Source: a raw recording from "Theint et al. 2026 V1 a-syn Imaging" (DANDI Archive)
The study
The authors inject primary visual cortex (V1) of Thy1-jRGECO1a mice with alpha-synuclein pre-formed fibrils, which seed aggregates like those in Lewy body dementias, or with a control solution, and image the awake mice through a cranial window over the following months.

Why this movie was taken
It is one of many recordings of spontaneous or visually evoked activity; nobody chose it for what it shows. It shows upper-layer V1 of a head-fixed mouse 4 months after injection; the file does not say which injection. jRGECO1a, a red calcium indicator, brightens in neurons and their processes when they fire; it does not report aggregates. By protocol, gratings drifting in one of 8 directions were shown to the opposite eye for 1 s, with 3 s of gray screen between; onset times and directions are not in the file. Left: fluorescence. Right: rise above baseline (each pixel's 30th percentile in the clip), black 0% to white +75%; faint flickering grain is photon noise. The clip is a 59.6 s excerpt, 0.4 s per frame (4 raw frames averaged), single plane, 1.1 µm pixels. Frames were rigidly aligned; motion in depth remains and bleaching is uncorrected.

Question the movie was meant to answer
Which V1 neurons, if any, change their calcium signal while gratings are shown, when, and by how much?

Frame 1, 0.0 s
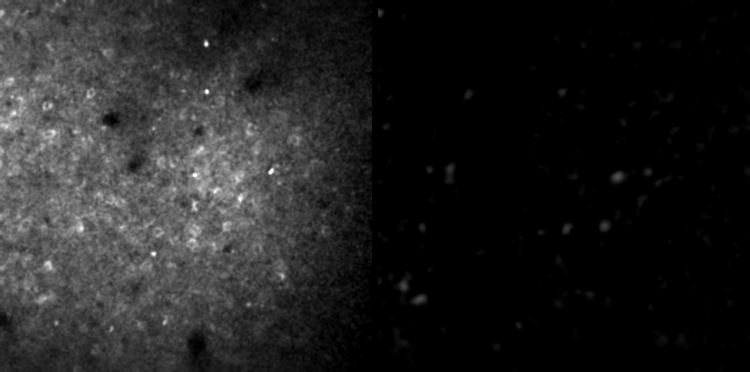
Excitatory neurons of upper-layer V1 receive visual input relayed through the thalamus and layer 4, along with input from neighbouring and higher cortical areas. When such a cell spikes, calcium enters through voltage-gated channels, binds jRGECO1a and brightens it. In Thy1-jRGECO1a mice the signal falls by half in only about 0.11-0.18 s once firing stops (PMC6181368), so a bout can be nearly gone one 0.4 s frame later. Many mouse V1 neurons prefer particular grating directions and fire sparsely, so each one-second grating should recruit only a subset, with locomotion and arousal adding activity of their own. Alpha-synuclein aggregates could disturb synapses and excitability, but this animal's injection is unknown, so one clip cannot show such an effect.

Many cell bodies appear as rings because the indicator fills the cytoplasm and largely spares the nucleus, set in a haze of labelled dendrites and axons (neuropil). The dark, indicator-free patches are probably blood vessels. The steady brightness of a few compact spots says little about firing.

At this moment the network is mostly quiet. A handful of scattered soma-sized spots, including a small group in the close-up, stand modestly above baseline, roughly a quarter at most, while most cells sit at or below baseline. These neurons have probably fired recently, but whether a grating drove them cannot be told from one frame.

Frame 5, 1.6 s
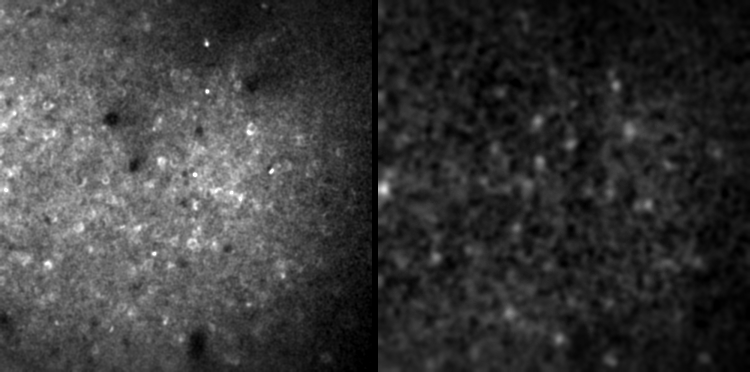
Activity has spread from a few cells to the network as a whole. The neurons standing above baseline at the start faded within about 0.8 s, while the neuropil between somata brightened step by step from 0.4 s, reaching about 9-11% above baseline over most of the field by 1.6 s. Such a haze sums calcium in many dendrites and axons, so it probably reflects widespread input and local firing. A grating could cause it, but so could arousal or locomotion.

Against it, a changing, sparse set of soma-sized spots rises higher. Two on the side of the field far from the strongest spot, which sits at the field's edge, appeared by 0.8 s, persisted at 1.2 s and had dimmed by 1.6 s, as expected for brief firing bouts.

Some somatic rings also sharpen or disappear in the raw fluorescence. That is partly what calcium entry and clearance do to a ring, though a small shift in depth could add to individual spots.

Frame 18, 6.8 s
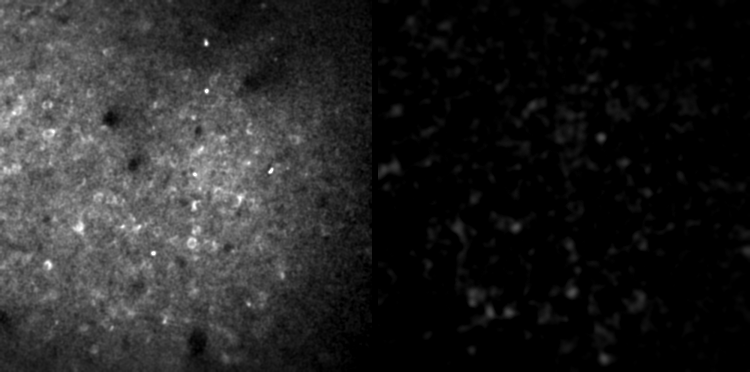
The ring-shaped neuron below the middle of the field fires a strong bout. Its soma goes from little or no rise at 1.6 s to at least +75% (the top of the scale) at 2.0-2.4 s, is still near the top at 2.8 s, falls to roughly half by 3.2 s and is near baseline by 4.0 s. Its ring stays in focus before and after, so calcium entry explains the flash better than a depth shift. The indicator clears within a few hundred milliseconds, so spiking probably continued for about a second.

Most neurons active around it differ from moment to moment, the sparse recruitment expected of this layer. Two somata lower in the field return, however. One is clearly up at 2.0 s, quiet at 4.0 s, strongly up at 6.0-6.4 s and nearly faded at 6.8 s. Another, beside the lower blood vessel, rises at 1.6 s and again at 5.6 s. Gaps of about 4 s fit the grating cycle, but two bouts each cannot establish locking.

The neuropil falls by 2.4-2.8 s, rises around 3.2 s, fluctuates, and is lowest at 6.8 s, again 4 s after the earlier dip. Shared input has probably waned.

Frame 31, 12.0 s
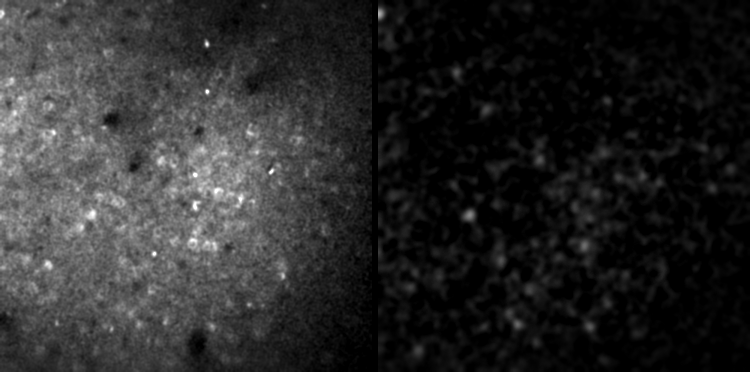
The network drops into two field-wide lulls, re-engaging between them with different neurons in the lead. At 7.6 s almost every cell and the neuropil sit well below baseline while many somatic rings stay distinct. The neuropil recovers from 8.0 s, forms a broad, low haze around 8.8-9.6 s, then sinks to about 10% below baseline at 10.8 s before returning to baseline. The compact bright spots lose little brightness in these lulls, so a loss of illumination is unlikely and reduced shared input fits better.

Individual somata peak on different schedules. Two rise strongly at 9.6 s and fade by 10.4 s, while several weaker ones persist into 10.4 s. A soma beside the lower blood vessel also fires at 9.6 s, after bouts at 1.6 and 5.6 s, so three bouts are now spaced exactly one grating cycle apart. The ring-shaped neuron below the middle reaches at least +75% at 10.4 s, drops to about +30% at 10.8 s and returns to the top at 11.2 s, which probably reflects two bursts; its ring is near resting brightness at 12.0 s. This is the cell that fired at 2.4 s, two cycles earlier.

Another soma, up at 8.4-8.8 s, rises again at 11.6-12.0 s. That spacing is close to the grating cycle, but two bouts cannot separate visual drive from spontaneous firing.

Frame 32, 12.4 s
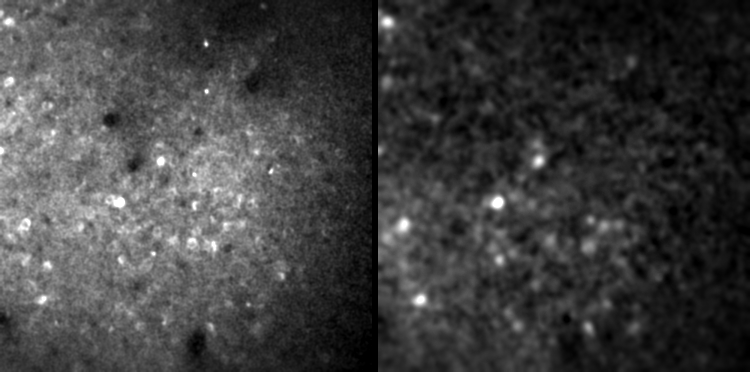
At least five scattered neurons and the neuropil brighten together within one 0.4 s step, the most synchronous recruitment so far. Several somata jump from near baseline to roughly +75% or more, while the haze climbs from almost nothing to about 10-15% across most of the field. A shared volley of input probably depolarised many dendrites and pushed only a subset of cells into burst firing. A grating could do this, and 12.4 s comes about one cycle after the partial neuropil recovery that began at 8.0 s, but arousal or locomotion remains possible.

For two of the neurons near the middle, faint rings were already in focus at 12.0 s, so calcium entry explains their flash best. Two others, toward the edge, were indistinct before, so a depth shift could add to their rise. The soma highest at 12.0 s falls modestly, from about 35% to 24%, as expected once its spikes stop while the surrounding haze rises.

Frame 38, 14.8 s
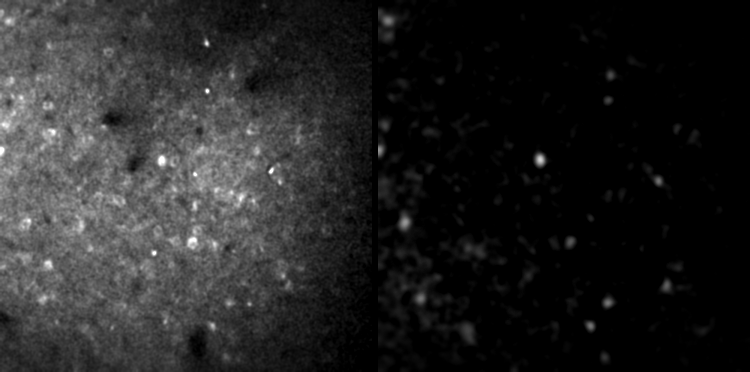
The volley breaks up into staggered single-cell bouts, then part of the same group fires again. The neuropil falls by 12.8 s while somata diverge: the brightest central neuron drops to about half, one near the edge stays at the top of the scale until it fades at 13.2 s, and a corner neuron stays near the top from 12.4 to 13.6 s. Another lower in the field flashes mainly at 13.2 s.

At 14.0-14.4 s the haze returns and at least four of the 12.4 s neurons rise again, alongside others, including the ring-shaped neuron below the middle at 14.4 s. Their relative strengths differ from the first volley, which argues against a depth shift alone. Volleys under 2 s apart cannot both be grating onsets; one could follow onset and the other offset, or recurrent firing or arousal could contribute. The soma beside the lower blood vessel fires at 13.6 s, its fourth bout at 4 s spacing, and the ring-shaped neuron fires 4 s after its 10.4 s bout, so some cells now look locked to the grating cycle.

By 14.8 s the neuropil is below baseline and most somata have dimmed, though one central neuron stays near +50%. This drop comes 4 s after the 10.8 s lull, so shared input probably wanes at a fixed point in the cycle.

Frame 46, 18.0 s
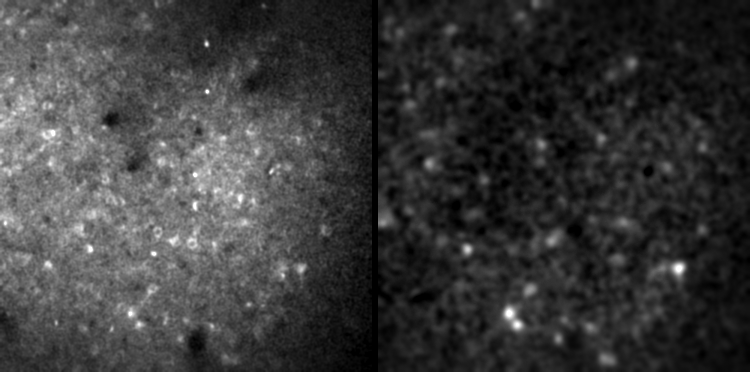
Firing passes among small groups of lower-field neurons while the shared signal rises and falls. The central neuron fades by 15.2 s. A neuron toward the edge flashes to the top of the scale at 15.6 s. Two neighbours already modestly up at 14.8 s then peak in turn, the first at the top of the scale at 16.0 s and the second at 16.4 s, and both weaken by 16.8 s. The edge neuron flashes again at 16.8 s, and the soma beside the lower blood vessel fires at 17.6 s, its fifth bout on an exact 4 s spacing. By 18.0 s, an adjacent pair jumps to about +70% within 0.4 s while another neuron strengthens. The staggered peaks suggest cells with different inputs or preferences; the pair may share input.

The neuropil is broadly raised at 16.0 s, collapses at 16.4 s, recovers on only one side at 16.8 s and is broadly raised again at 17.6-18.0 s. The 16.4 s collapse falls exactly 4 s after the 12.4 s volley, so shared input varies between cycles even while single cells keep time.

A compact spot looks dark against the raised haze at 18.0 s, but the other compact spots keep their usual brightness, so this does not show a field-wide depth shift.

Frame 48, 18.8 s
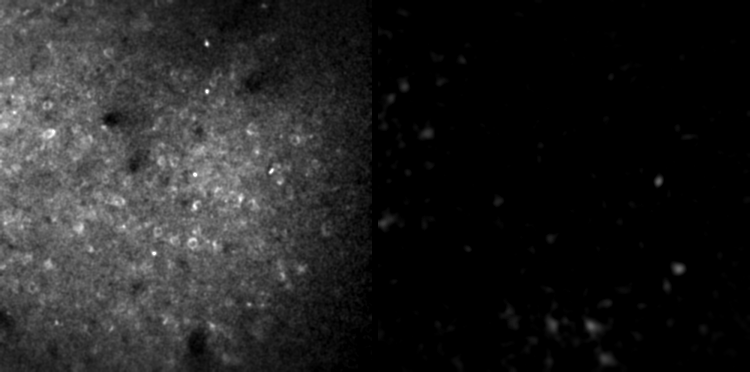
The network drops into another field-wide lull, with calcium bouts ending at different rates. A central neuron, modestly up at 18.0 s, rises strongly at 18.4 s alongside its ring-shaped neighbour. By 18.8 s both are near or below baseline, although the neighbour's ring stays in focus, as expected when spiking stops and the fast indicator clears. The strong neuron toward the edge stays near the top of the scale at 18.4 s and still stands clearly above baseline at 18.8 s, so it probably fired a little longer.

One member of the adjacent pair falls to about a quarter of its peak within 0.4 s of its flash, while its partner fades over two frames. Both rates fit calcium clearance in these mice, so their joint start may still reflect shared input.

The neuropil persists at 18.4 s, then falls below baseline almost everywhere. This is the third lull in a row at 4 s spacing, after 10.8 and 14.8 s. Compact bright spots dim less than the tissue around them, so waning or suppressed shared input at one point in the grating cycle explains the lull better than a loss of light, though a small depth shift could deepen it.

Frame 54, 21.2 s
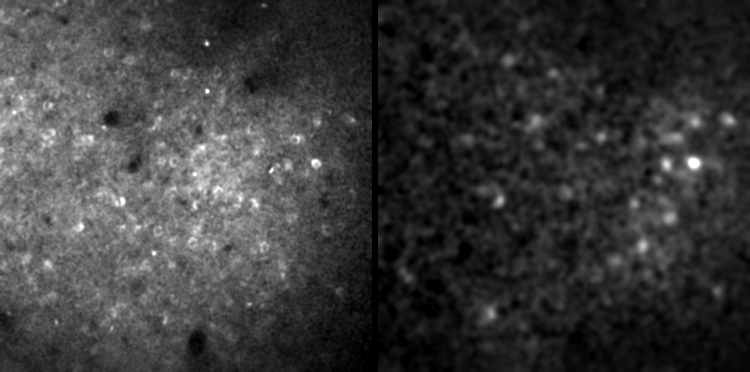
The network leaves its lull through one isolated bout, then recruits a chain of neurons clustered on one side of the field. At 19.6 s a central soma, the immediate neighbour of the ring-shaped neuron below the middle, jumps to the top of the scale while the neuropil returns only to baseline. It falls to about +15% by 20.0 s, while its neighbour's ring stays distinct. A brief burst followed by calcium clearance explains this. It fires while most of the network is quiet, so its input probably differs from its neighbour's.

From 20.4 s the neuropil rises broadly, most strongly on that side, where it reaches about 20%. One neuron there stays at the top of the scale until 20.8 s and fades by 21.2-21.6 s, as a neighbour, already up at 20.8 s, reaches the top. Such staggered peaks suggest shared local input reaching cells with different preferences or thresholds.

The 20.4 s rise comes two grating cycles after the 12.4 s volley, so visual drive regains some support, though 16.4 s did not fit. Compact spots stay near their usual brightness as other rings brighten, so rising calcium is the better explanation for those rings.

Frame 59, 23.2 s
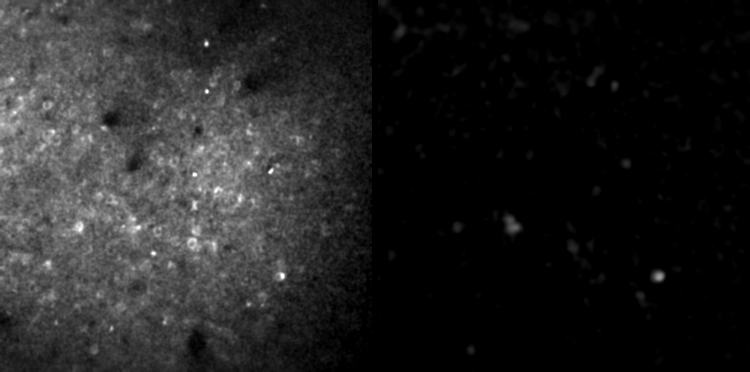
Activity leaves the clustered neurons and passes to a different, lower-field group before the network drops into another lull. By 21.6 s most of the cluster has faded, and the soma beside the lower blood vessel fires, its sixth bout at 4 s intervals. At 22.0 s, with the neuropil broadly raised, the ring-shaped neuron below the middle jumps from near baseline to at least +75%. It stays there at 22.4 s, falls to about half by 22.8 s and is near baseline at 23.2 s. Its ring is in focus before and after, so a burst of spikes and then calcium clearance explains this best. Its earlier strong bouts, at 2.0, 10.4 and 14.4 s, began at nearly the same point in the four-second cycle. At least three lower neurons rise alongside it and fade between 22.8 and 23.2 s.

At 23.2 s the neuropil sinks below baseline almost everywhere, yet one lower neuron brightens to roughly half scale. Compact spots stay bright, so reduced shared input is more plausible than lost light. Lulls at 10.8, 14.8, 18.8 and 23.2 s fit the grating cycle to within a frame, and the repeated bouts of the vessel-side neuron make the same case at the level of one cell, although the onset times remain unknown.

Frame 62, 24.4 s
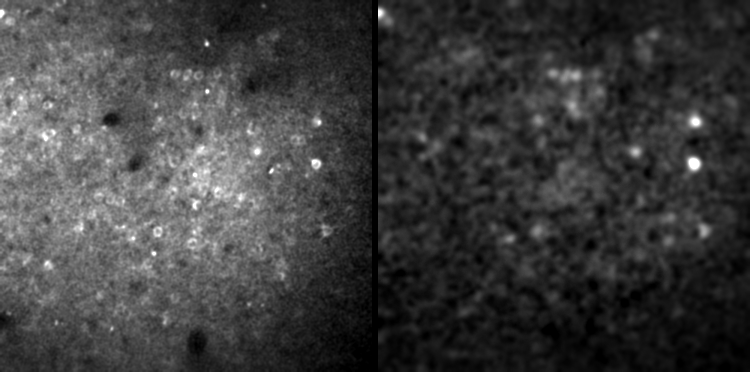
The network climbs out of its lull again, with the neuropil leading and a few neurons then firing strongly. The neuropil recovers slightly at 23.6 s and spreads into a broad, low haze by 24.0-24.4 s, while the lower neuron active at 23.2 s fades to a faint rise within 0.4 s. One neuron toward the edge rises clearly at 24.0 s and nears the top of the scale at 24.4 s, when a neighbour climbs from about +20% to at least +75%. A corner neuron is already high at 24.0 s. Shared input probably excites many dendrites weakly and drives only a few somata to burst.

A row of neurons whose rings sharpen together rises by up to about 45%. Compact spots keep their overall brightness, so a common input to this row is at least as likely as a shift in depth, although a small shift cannot be excluded.

The 24.4 s recruitment falls one grating cycle after the 20.4 s rise and three after the 12.4 s volley, so visual drive gains support, though onset times are unknown and the 16.4 s collapse shows that cycles differ.

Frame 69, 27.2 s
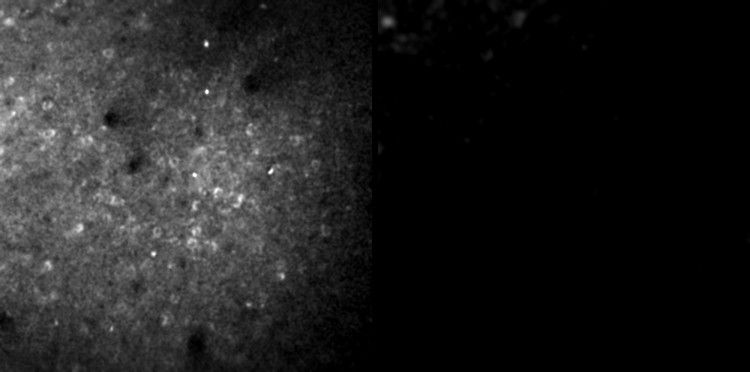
The 24.4 s recruitment runs down at different rates. One edge neuron stays at the top of the scale through 25.2 s, is still strongly raised at 25.6 s and is near baseline by 26.4 s, as expected if spiking continued for about a second and calcium then cleared. Its neighbour falls to about a third of its peak by 24.8 s and further by 25.2 s, which fits a short burst and the fast indicator. The row fades by 25.6 s, while the neuropil thins through 26.4 s. A few lower neurons rise at 25.6 and 26.4 s, among them the soma beside the lower blood vessel at 25.6 s, on its four-second schedule. Another soma above the middle rises at 26.8 s, so sparse firing continues as shared input probably wanes.

At 27.2 s nearly the whole field falls below baseline within 0.4 s, sparing only one corner. Overall brightness drops by about 14%, yet compact spots lose much less and the field does not shift sideways. Altered light would dim the spots too, so a fall in shared calcium is the better explanation, with a small depth shift not excluded. The lull comes 4 s after the one at 23.2 s, which strengthens the case that lulls mark one point in the grating cycle.

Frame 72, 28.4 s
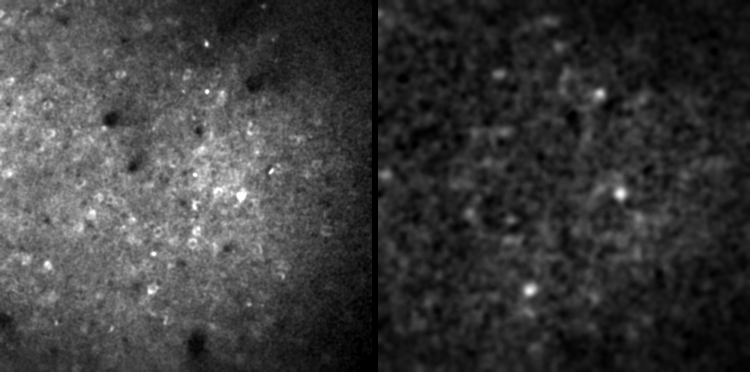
The network regains its sparse firing as the field-wide lull at 27.2 s ends. Most tissue returns to baseline or slightly above within 0.4 s. So quick a return fits shared input resuming across the field, because the neuropil signal sums many processes and this indicator rises and clears quickly.

One neuron right of the middle stands at the top of the scale at 27.6 and 28.0 s, then is slightly weaker but still strong at 28.4 s. A soma was already visible there at 27.2 s, so sustained or repeated spiking probably explains most of its rise. A neuron just above it is clearly up at 27.6 s and weaker afterwards. A lower neuron goes from clearly raised at 27.6 s to weaker at 28.0 s and strong at 28.4 s; its faint ring remains visible during the dip, so renewed firing is plausible.

The neuropil forms a broad haze by 28.0-28.4 s, one grating cycle after 24.4 s, so shared activity keeps to the four-second rhythm. Few somata join this time, as expected if each grating direction suits only some cells, but directions are unknown.

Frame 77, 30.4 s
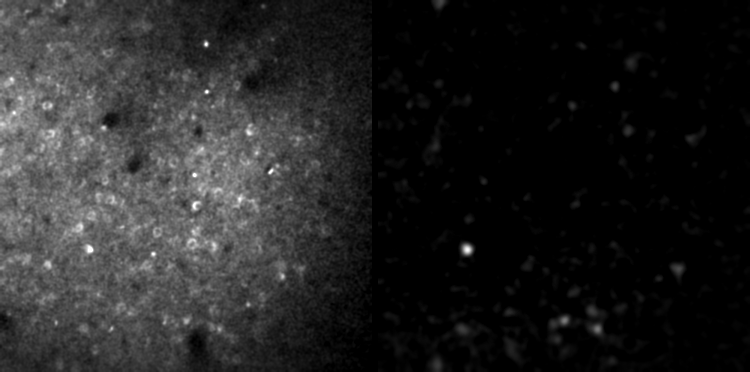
The network winds down from the 28.4 s recruitment into another field-wide lull, with single neurons still firing. Neuropil stays broadly raised through 28.8-29.2 s, thins at 29.6-30.0 s and is below baseline almost everywhere by 30.4 s. The strong neuron right of the middle fades over about 0.8 s. The lower neuron halves with each frame, from about 66% to 33% to 13%, so both declines fit falling spike rates and calcium clearance.

One neuron near the edge rises at 28.8 s, reaches the top of the scale at 29.2 s and is weak by 29.6 s; its ring is visible on either side of the peak, so a short spike burst fits best. The soma beside the lower blood vessel fires at 29.6 s, again 4 s after its last bout.

At 30.4 s another lower neuron, raised at 30.0 s, becomes strong. It also rose at 26.0-26.4 s, one cycle earlier, so the vessel-side soma is not the only one keeping time. Waning input probably explains the gradual fade of the haze. The lull is still deepening at 30.4 s, so its full depth may again come close to one grating cycle after 27.2 s.

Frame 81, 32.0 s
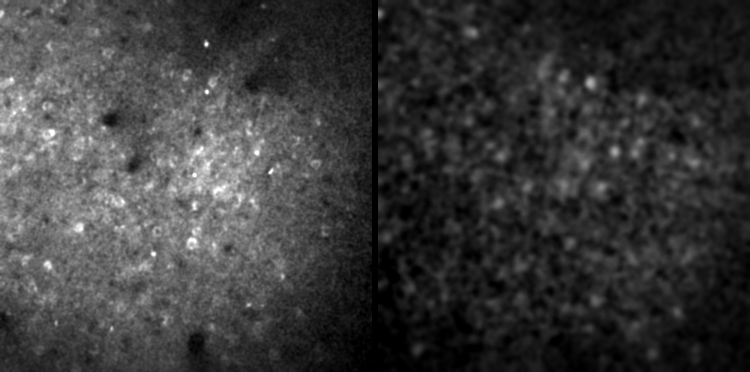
The network emerges from its lull with widespread but weak recruitment. First, the lull deepens at 30.8 s, when nearly all tissue falls below baseline, 3.6 s after the 27.2 s low and within a frame of the grating cycle. The strong lower neuron falls from about 63% to 14% within that 0.4 s, which this fast indicator allows once spiking stops.

The neuropil returns across most of the field by 31.2 s and strengthens through 32.0 s, most clearly in the middle and upper part. Many somata there rise modestly, and none reaches the top of the scale. Shared input has probably returned, depolarising many dendrites while driving only brief firing. Membership changes quickly: a pair near one corner is up at 31.2 s and largely faded at 31.6 s, whereas one upper neuron strengthens from 31.6 to 32.0 s.

The haze peaks at 32.0 s, within a frame of one grating cycle after its 28.4-28.8 s peak, so the four-second rhythm of shared activity holds. Most compact spots keep near their usual brightness, so a depth shift is not needed to explain the turnover.

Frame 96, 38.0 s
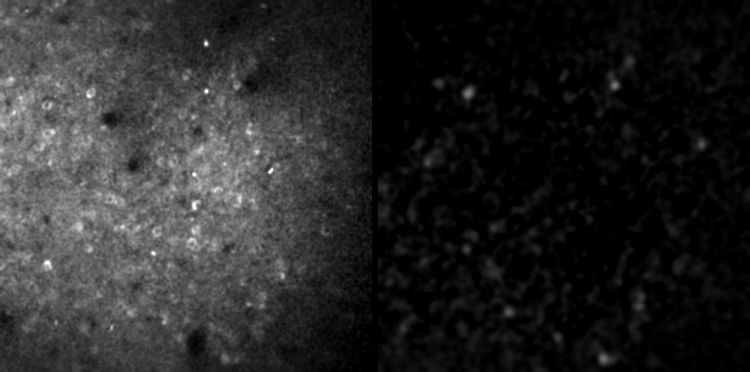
The ring-shaped neuron below the middle fires the strongest bout of this stretch. It is near baseline at 32.8 s, at least +75% at 34.0 s, about half at 34.8 s, back at the top at 35.2 s and near resting brightness by 36.0 s. Its ring is visible before and after, so repeated spiking explains this better than motion. This is the cell that flashed from 2.0, 10.4, 14.4 and 22.0 s. All these bouts began near the same point in the four-second cycle, but only in some cycles, as a direction-selective neuron would do. With directions unknown this remains a guess.

Other neurons join only partly: several are strong or moderate at 34.0 s, and a different lower set is raised by 35.2 s, consistent with sparse recruitment. The soma beside the lower blood vessel fires at 33.6 and 37.6 s, still on schedule. An upper neuron beside the upper vessel is strong at 33.6-34.4 s and up again at 37.2-38.4 s, one cycle later. The neuropil is patchy around 34-36 s, then brightens broadly at 37.2 s, when an edge neuron also fires.

By 38.0 s the neuropil has sunk back to baseline and no further, while compact spots stay bright, so this is an ordinary return to rest and not a deep lull.

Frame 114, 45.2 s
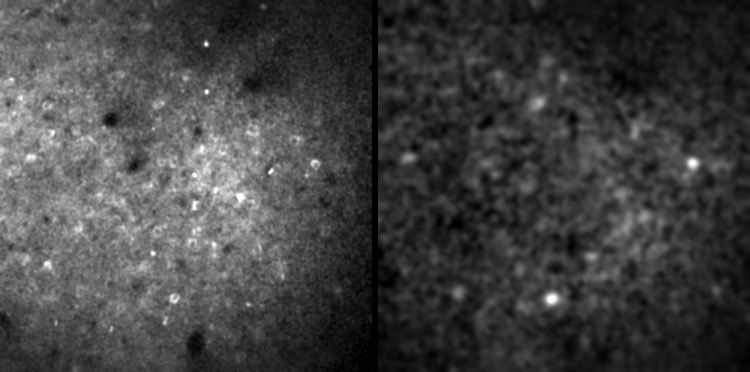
The network passes from sparse firing through its longest lull into a broad recruitment. At 39.2 s two lower-middle neurons are strongly raised while most neuropil is low; both have faded by 40.4 s, as a weak haze returns after a low at 39.6 s. A different lower-field set follows at 41.6 s, including a modest rise in the ring-shaped neuron below the middle and another bout of the vessel-side soma on its four-second schedule, so sparse firing continues with changing members.

From 42.4 to 44.0 s nearly every cell is below baseline, with lows of about 10% at 42.8-43.2 s, although many rings stay sharp and compact spots dim less than the tissue. Withdrawn or suppressed shared input is therefore the likeliest cause. One of the 39.2 s neurons fires again in this dim field, peaking at 43.6 s, 4.4 s after its last peak, so it may prefer the quiet part of the cycle.

Neuropil is raised almost everywhere from 44.4 s, when one lower neuron leads at the top of the scale, and peaks at about 15% by 45.2 s, with two ring-shaped neurons near the top. Shared input probably returned, and 44.4 s falls exactly eight grating cycles after the 12.4 s volley. The two rings were indistinct at 44.0 s but brighten as calcium enters, so a depth shift need not be invoked.

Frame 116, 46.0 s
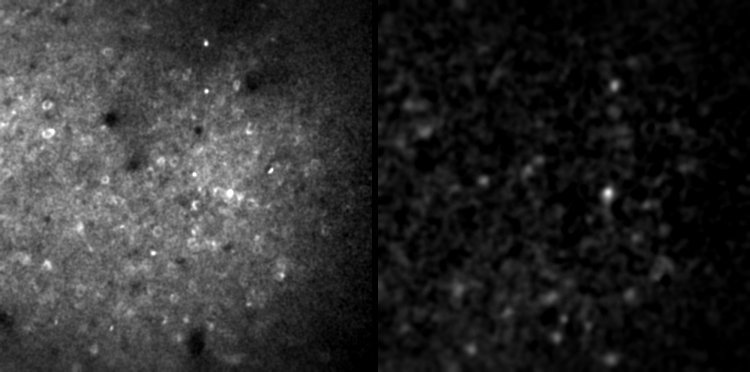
The broad recruitment at 45.2 s collapses within 0.8 s, leaving a few newly active neurons. The neuropil thins by 45.6 s and is near baseline by 46.0 s, so shared input has probably waned.

The edge neuron steps from the top of the scale to roughly half and then to near baseline, as expected for calcium clearance after a short burst. The lower ring-shaped neuron falls from the top to under 30% within 0.4 s, faster than its partner but well within what this indicator allows once spiking stops, so its bout probably ended earlier.

Other cells take over. A neuron near an upper blood vessel and two in the lower field are up at 45.6 s, then weaken. One of the lower two is the soma beside the lower vessel, firing on its four-second schedule; the upper-vessel neuron also fires near the same point in the cycle as its earlier bouts. One right of the middle, modest at 45.6 s, becomes strong at 46.0 s, probably as spiking builds against falling neuropil.

The turnover therefore looks like a change in which cells are driven: the neurons of the broad rise give way to a set that fires about 1.2 s later in the cycle.

